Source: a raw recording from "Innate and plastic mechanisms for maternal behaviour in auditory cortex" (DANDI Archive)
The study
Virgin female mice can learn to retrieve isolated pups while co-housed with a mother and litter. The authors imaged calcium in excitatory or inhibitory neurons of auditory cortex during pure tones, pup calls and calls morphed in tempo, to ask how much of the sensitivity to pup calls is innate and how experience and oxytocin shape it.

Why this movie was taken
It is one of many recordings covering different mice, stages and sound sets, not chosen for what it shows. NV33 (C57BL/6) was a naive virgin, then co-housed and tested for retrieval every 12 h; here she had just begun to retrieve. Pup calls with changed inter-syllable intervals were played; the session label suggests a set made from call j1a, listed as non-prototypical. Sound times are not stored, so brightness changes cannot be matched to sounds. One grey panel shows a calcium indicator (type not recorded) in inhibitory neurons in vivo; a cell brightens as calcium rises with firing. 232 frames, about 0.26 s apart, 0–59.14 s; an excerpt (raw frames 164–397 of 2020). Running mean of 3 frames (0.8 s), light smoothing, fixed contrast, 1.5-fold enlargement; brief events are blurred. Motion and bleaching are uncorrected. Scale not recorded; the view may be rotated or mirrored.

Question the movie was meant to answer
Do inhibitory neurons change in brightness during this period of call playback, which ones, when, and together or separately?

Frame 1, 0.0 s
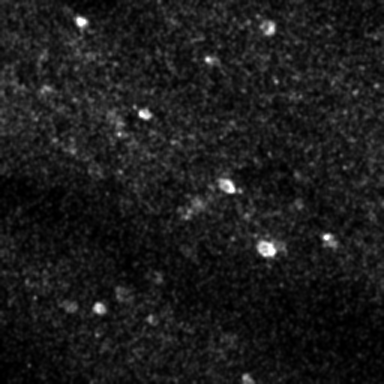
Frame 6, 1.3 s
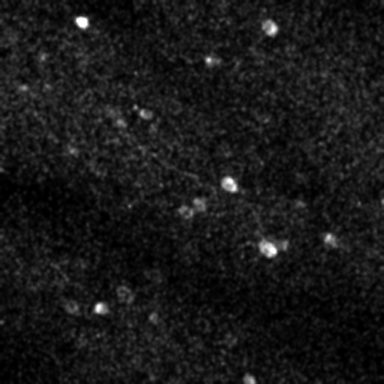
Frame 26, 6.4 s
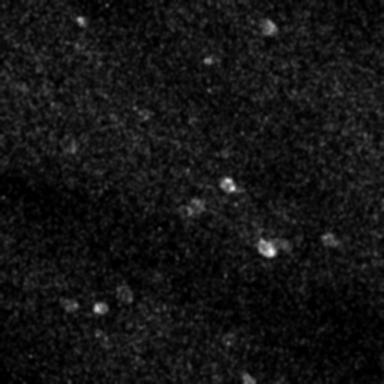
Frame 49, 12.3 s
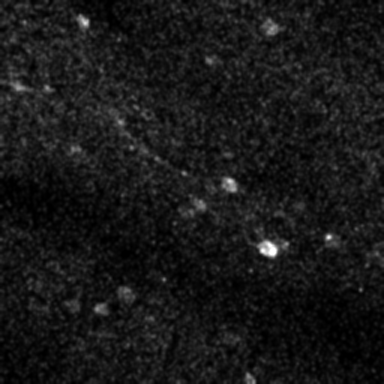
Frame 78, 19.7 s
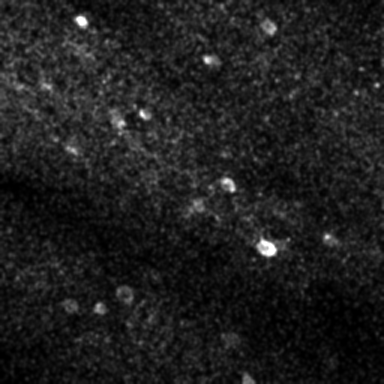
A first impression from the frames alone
The roughly 10 s series of shared rises may start at 0 s and skip one beat near 10 s. The notes list shared rises near 20, 30, 40 and 50 s. The first frame also looks like the tail of such a rise: the compact left-cluster soma is solid and bright, the neuropil around it is raised, and both are low by 3.3 s. With this event the series is about 0, (10 missing), 20, 30, 40, 50 s. A regular series with one missing beat fits a fixed schedule with a failed, silent or different trial, and fits less well with drifting spontaneous rhythms. The frames show the first-frame state and the four later rises. The 0 s onset is not seen, and any link to calls is inference. Slow vessel oscillation or arousal remains possible because each later rise comes with tissue movement.

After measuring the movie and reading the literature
Shared brightening keeps a ten-second clock, skipping once
In this mouse's hearing cortex one patch of tissue, with a changing minority of its inhibitory neurons, brightened on 4 of 5 ticks of a 10.24-second clock that probably marks the sounds, and the one silent tick is ordinary because other recordings miss about half.

What cannot be tested comes first. Sound times and identities are not stored, so no rise can be matched directly to a call, and the source Methods could not be opened.

The first reader's observation holds. The left neuropil brightens four times, with half-rise times 19.71, 29.70, 39.94 and 50.18 s. The clip also opens on a decaying event: 0 of 141 off-beat frames are as bright in the left neuropil or the compact cell. Its decay and spatial map fit the later beats. Its onset lies outside the excerpt. At 9 s, 0 of 16 cells pass 2 robust SD.

'Together' must be narrowed. The beats recruit 7, 6, 3 and 2 of 16 cells, and only one cell responds on all four. The 30 s map does not resemble those at 40 and 50 s. The consistent part is left-field neuropil plus one cell, joined by a changing minority.

The schedule reading is well supported but inferred. Here the period is 40 frames, and it survives removal of motion. Rises follow raw frames 240, 280, 320 and 360. In the three other call-playback mice the pooled phase agrees with the same absolute frame count (p 0.001); dropping the strongest movie leaves p 0.004. An internal rhythm should not know frame numbers. Recording lengths equal whole trials plus half an interval, and the tone movie has mainly a 20-frame component.

Evidence against: two of four other call movies have no significant 40-frame period. Only 11 of their 22 beats pass the off-beat 95% level, and 6 of 11 do in the tone movie. The phase scan in this movie alone gives p 0.051. Motion explains 48% and 32% of neuropil variance in NV106 and NV28.

Could processing create it? A three-frame running mean cannot make a 40-frame period, and non-overlapping frames return 39.5 frames in 3 of 3 subsamples. Averaging does blur onset by about a frame. Excerpting hides the first onset and the remaining trials: 6 of about 50 intervals are visible. Single-plane imaging cannot fully exclude focus change.

The miss is therefore ordinary on present evidence. Half the beats in other call movies also lack a clear whole-field rise. An ineffective tempo, state, or an undelivered sound cannot be separated. The nearest opened paper, PMC12866753, already describes coordinated response failures in mouse auditory cortex, mostly in sleep; what is left is one candidate case in inhibitory cells. The practical gain is a likely way to recover playback timing from frame numbers.

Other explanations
Spontaneous or arousal rhythm: about 0.08. For: variable amplitude, skips, 2 of 4 call movies not periodic. Against: pooled phase across other mice (p 0.001), and a mainly 20-frame pattern with tones.
Movement, focus or vessel oscillation: about 0.03. For: the dark band brightens too, likely stray neuropil light. Against: motion R2 0.03 here and the period survives regression. In NV106 and NV28 motion explains 48% and 32%, so they are weaker support. The image-similarity regressor is only a proxy for focus.
Acquisition chunking at 40 frames: about 0.04. Against: 20-frame component in tones and different cells at each beat.
0 s state not a beat: about 0.1. For: UL, UR and b100 high too and onset unseen. Against: decay and map match.
A 5.12 s call schedule with half the sounds ineffective: about 0.05; 1 of 6 half-beats shows more than one cell (45 s, 2 of 16).

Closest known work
Nearest opened: PMC12866753 (matching abstract passage only): mouse auditory cortex shows coordinated population response failures on a fraction of sounds, mainly in sleep, rarely awake. Same: a shared miss to a presumed sound. Differs: cell class, sleep, known sound times. Left as new: only one candidate miss in inhibitory cells near retrieval onset.
PMC8387235 (opened passages): auditory cortical call responses grow up to retrieval onset by photometry and units; no inhibitory two-photon trials.
PMC13321355 (opened passages): c-Fos maps of call responses; cites the source.
PMC7677212 (source, not opened; abstract only): inhibitory tempo tuning in these data.
PMC10499203, PMC6997498 (abstracts only): background.

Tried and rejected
Claim in my first draft that NV47 followed 6 of 6 beats: withdrawn, 4 of 6 pass the off-beat 95% level.
Claim that neurons in general light up together: narrowed, 2-7 of 16 cells per beat.
Tempo order from response width: left-neuropil rho 0.8 (two alignments tie), other signals disagree, n = 4; not supported.
5.12 s schedule for calls, motion as cause, and 45 s or 12 s events as extra beats: not supported.

